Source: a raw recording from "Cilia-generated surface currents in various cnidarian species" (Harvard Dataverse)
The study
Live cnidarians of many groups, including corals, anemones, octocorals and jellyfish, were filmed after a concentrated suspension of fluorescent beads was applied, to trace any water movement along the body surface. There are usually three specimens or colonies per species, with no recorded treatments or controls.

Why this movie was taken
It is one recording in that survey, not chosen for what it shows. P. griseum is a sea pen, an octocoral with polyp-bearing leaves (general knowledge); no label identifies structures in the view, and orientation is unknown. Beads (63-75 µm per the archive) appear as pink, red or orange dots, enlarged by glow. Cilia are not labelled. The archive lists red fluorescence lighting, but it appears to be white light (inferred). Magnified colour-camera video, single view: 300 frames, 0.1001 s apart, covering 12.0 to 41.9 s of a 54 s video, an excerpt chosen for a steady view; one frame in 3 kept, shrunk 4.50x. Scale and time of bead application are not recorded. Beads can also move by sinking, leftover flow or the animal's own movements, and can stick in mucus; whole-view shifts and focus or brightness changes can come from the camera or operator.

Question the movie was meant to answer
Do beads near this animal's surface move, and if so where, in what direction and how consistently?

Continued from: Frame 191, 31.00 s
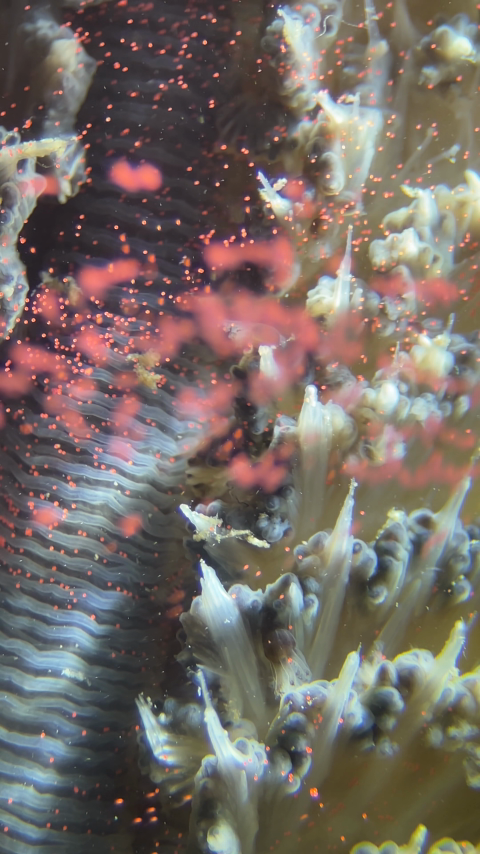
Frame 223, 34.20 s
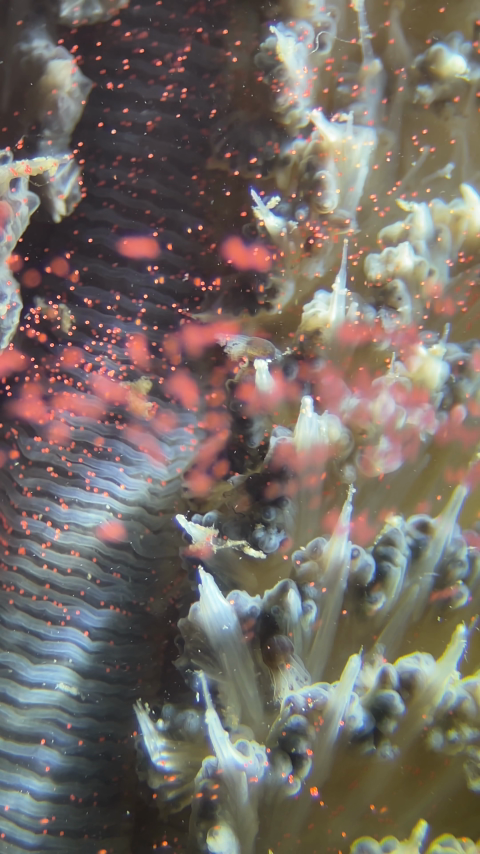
The folded wall keeps creeping toward the lower folds, so its movement is sustained, not flicker. The attached scrap travels steadily by about 5-6% of the field's width in 3.2 s, the upper leaf spikes 3-4%, and the lowest spikes and held beads almost nothing. Such graded displacement fits gradual shortening, bending or deflation of the rachis or leaf, probably by muscle. Camera tilt over tissue at different depths remains possible, and no polyp visibly opens.

The overlying current is still faster, more oblique and unpulsed: the blurred double clump covers about 28%, near 9% per second, and slides to the leaf margins. Blurred beads over the lower folds manage about half that. They now run nearly straight, tipping slightly toward the lower folds, so the convergence I called clearer at 29.30 s has weakened, and part of the rafts' slant may be a shared image shift. External or leftover circulation remains likeliest; ciliary transport must be judged relative to this moving wall.

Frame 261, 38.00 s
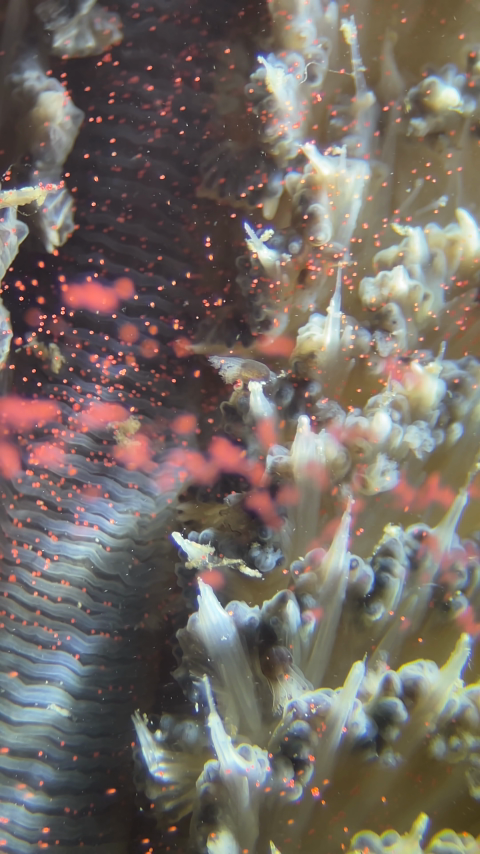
The colony's slow deformation continues and now forms a clear gradient along its length. Over 3.8 s the upper leaves and the scrap on the folds shift about 7% of the field's width toward the lower folds, the middle spikes about 4%, the lowest spikes 2-3%, and the held bead beside the lower polyps almost nothing. The upper tissue also swings slightly sideways. Gradual shortening or bending of the colony, probably muscular with some loss of internal water, fits this better than a uniform camera shift, though tilting relative to the camera remains possible.

The overlying current continues without surges: a blurred bead over the upper folds crosses about 35% of the width to the leaves, and one over the lower folds about 22%. Both now slant toward the lower leaves, even after allowing for tissue movement, so the convergence I described at 29.30 s was temporary and gives little support for siphonozooid intake. Passing rafts uncover still-withdrawn polyps. No coherent ciliary stream is evident at the epithelium.

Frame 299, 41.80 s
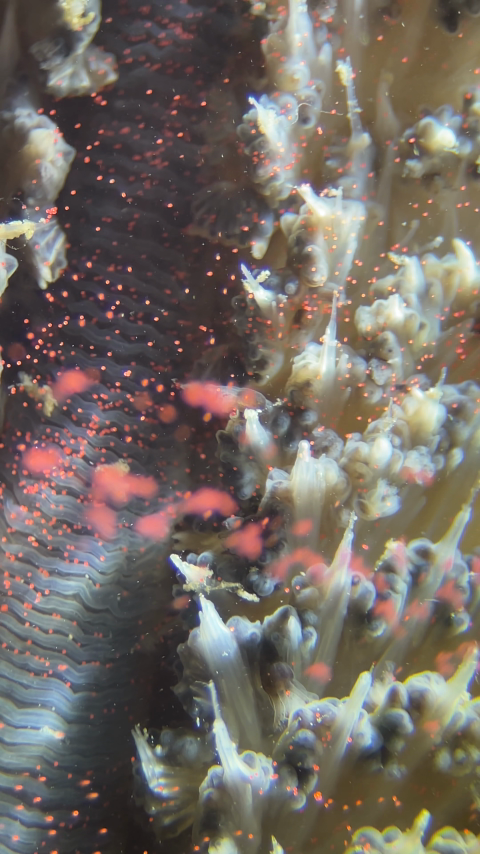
The colony keeps deforming, with no sign of recovery. The upper leaves and the scraps on the folded wall shift about 8–9% of the field's width toward the lower leaves, the middle spikes 5–6%, the lower ones about 3%, and the held bead about 2%. The distance between the larger scrap and that bead shrinks by about 5%, and the wall's folds crowd closer together. Slow muscular shortening with loss of canal water fits, but bending or tilting could foreshorten the colony similarly.

The current above now slants more strongly toward the lower leaves. The blurred double clump travels about a third of the width in 3.8 s, steadily, and a blurred bead over the lower leaves moves nearly as far in parallel. After subtracting tissue movement, both still slant. At the lower end of the wall more sharp beads stream across toward the leaves at about 3% per second, passing between beads that stay held. Other sharp beads over the folds lag in view while the folds slide beneath, so movement relative to tissue need not mean ciliary transport. Withdrawn polyps and the lack of any stream following the tissue leave external or leftover flow the likeliest driver, with weak ciliary flow unresolved.

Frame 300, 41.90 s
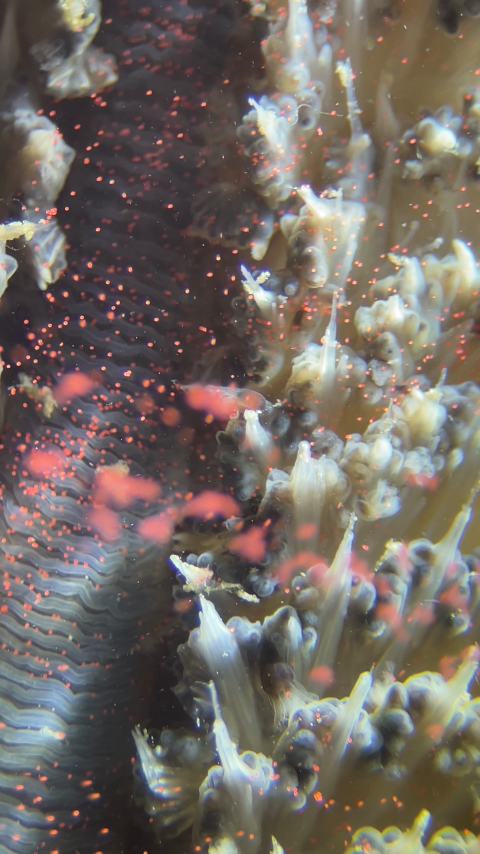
Over this last 0.1 s, the colony shows no resolvable change, while the water above it keeps flowing. The blurred clumps advance just under 1% of the field's width toward the leaf margins and toward the lower leaves, as their recent pace predicts. Slightly defocused beads near the upper folds move perhaps a third as far, and most sharp beads on the folds stay put, so the layered pattern persists. The slow wall deformation is too small to see in so short a step, and the polyps remain withdrawn.

Taken together, the movie shows beads always crossing the folds toward the leaves, fastest in layers that probably lie well above the tissue. Their heading turned steadily, by about 80°, from a slant toward the upper leaves to a slant toward the lower ones, and their speed fell to less than half before partly recovering. A slowly turning external or leftover circulation is the likeliest driver. Beads near the epithelium are mostly held or lagging while the wall itself creeps, so ciliary transport is neither demonstrated nor excluded.

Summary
The sea pen is a colony of polyps on a shared body that water can inflate and muscle can shorten. Its leaves, probably stiffened by sclerites, line a pleated wall that is probably the rachis. I saw no polyp open. From 12.00 s, blurred bead rafts drifted across the wall toward the leaf margins. Sharper beads often lagged or stayed put, suggesting slower water, or mucus holding them, near the epithelium. The current fell from about 14% of the field's width per second to about 10% by 18 s and 5–6% by 25–27 s, then partly recovered to 7–8%. Meanwhile its heading turned steadily by about 80°, from a slant toward the upper leaves, to straight across near 20 s, to a slant toward the lower leaves by the end.

The wall was never quite still: the scrap attached to it had crept about 1% of the field's width by 17.00 s, nearly 3% by 23.30 s and 10% by 31.00 s. By 41.90 s its distance to the held bead had shrunk by a little over a fifth, about half of that after 31.00 s. Muscular shortening with water loss could explain this; bending or tilting could mimic it. This slow movement does not explain the earlier, faster current.

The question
Partly answered. Beads move over the surface, from the folded wall toward the leaf margins throughout, but their direction swings and their speed varies, so the flow is locally coherent without being constant. Blurred layers move fastest; near the lower polyps many beads barely move, although from about 28 s some sharp beads also crossed that end at 3–5% per second. A current that turns and slows as a whole favours leftover or external circulation, and in two other colonies of this species the bead drift also faded in the 10–15 s after it was at its strongest. Height is judged only from focus. In a stony coral, cilia stirred vortices only 0.2–0.5 mm across beside the tissue (PMC7200650), unlike the broad, raft-carrying flow here. No stream consistently follows the tissue or visibly ends at a pore, so the movie does not show ciliary transport. Weak ciliary flow remains possible, hidden by the overlying current and moving wall.

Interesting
First, displacement is graded and accelerates: upper leaves and wall travel far while the lowest region stays nearly fixed. The colony may be shortening by muscle while expelling canal water, perhaps in response to handling. I am moderately confident that it deforms, less so about the cause; late, uneven tissue shifts also occur in the two other colonies. Two-angle filming with fixed landmarks, with and without a muscle relaxant, would test this.

Second, the wall's regular wavy pleats may store surface area, folding as the rachis deflates and smoothing as it fills. Two markers on the wall come about a fifth closer and the fold spacing tightens about as much, but tilt could cause that, so confidence is low. Measuring fold spacing through full inflation and contraction, with histology, would test it.

Third, some beads stay beside withdrawn polyps while rafts pass. Mucus may hold them for later cleaning or feeding, or they may simply have settled. Holding is fairly clear; mucus is a guess. Mucus staining, gentle rinsing and longer filming in still water with open and closed polyps would separate these.

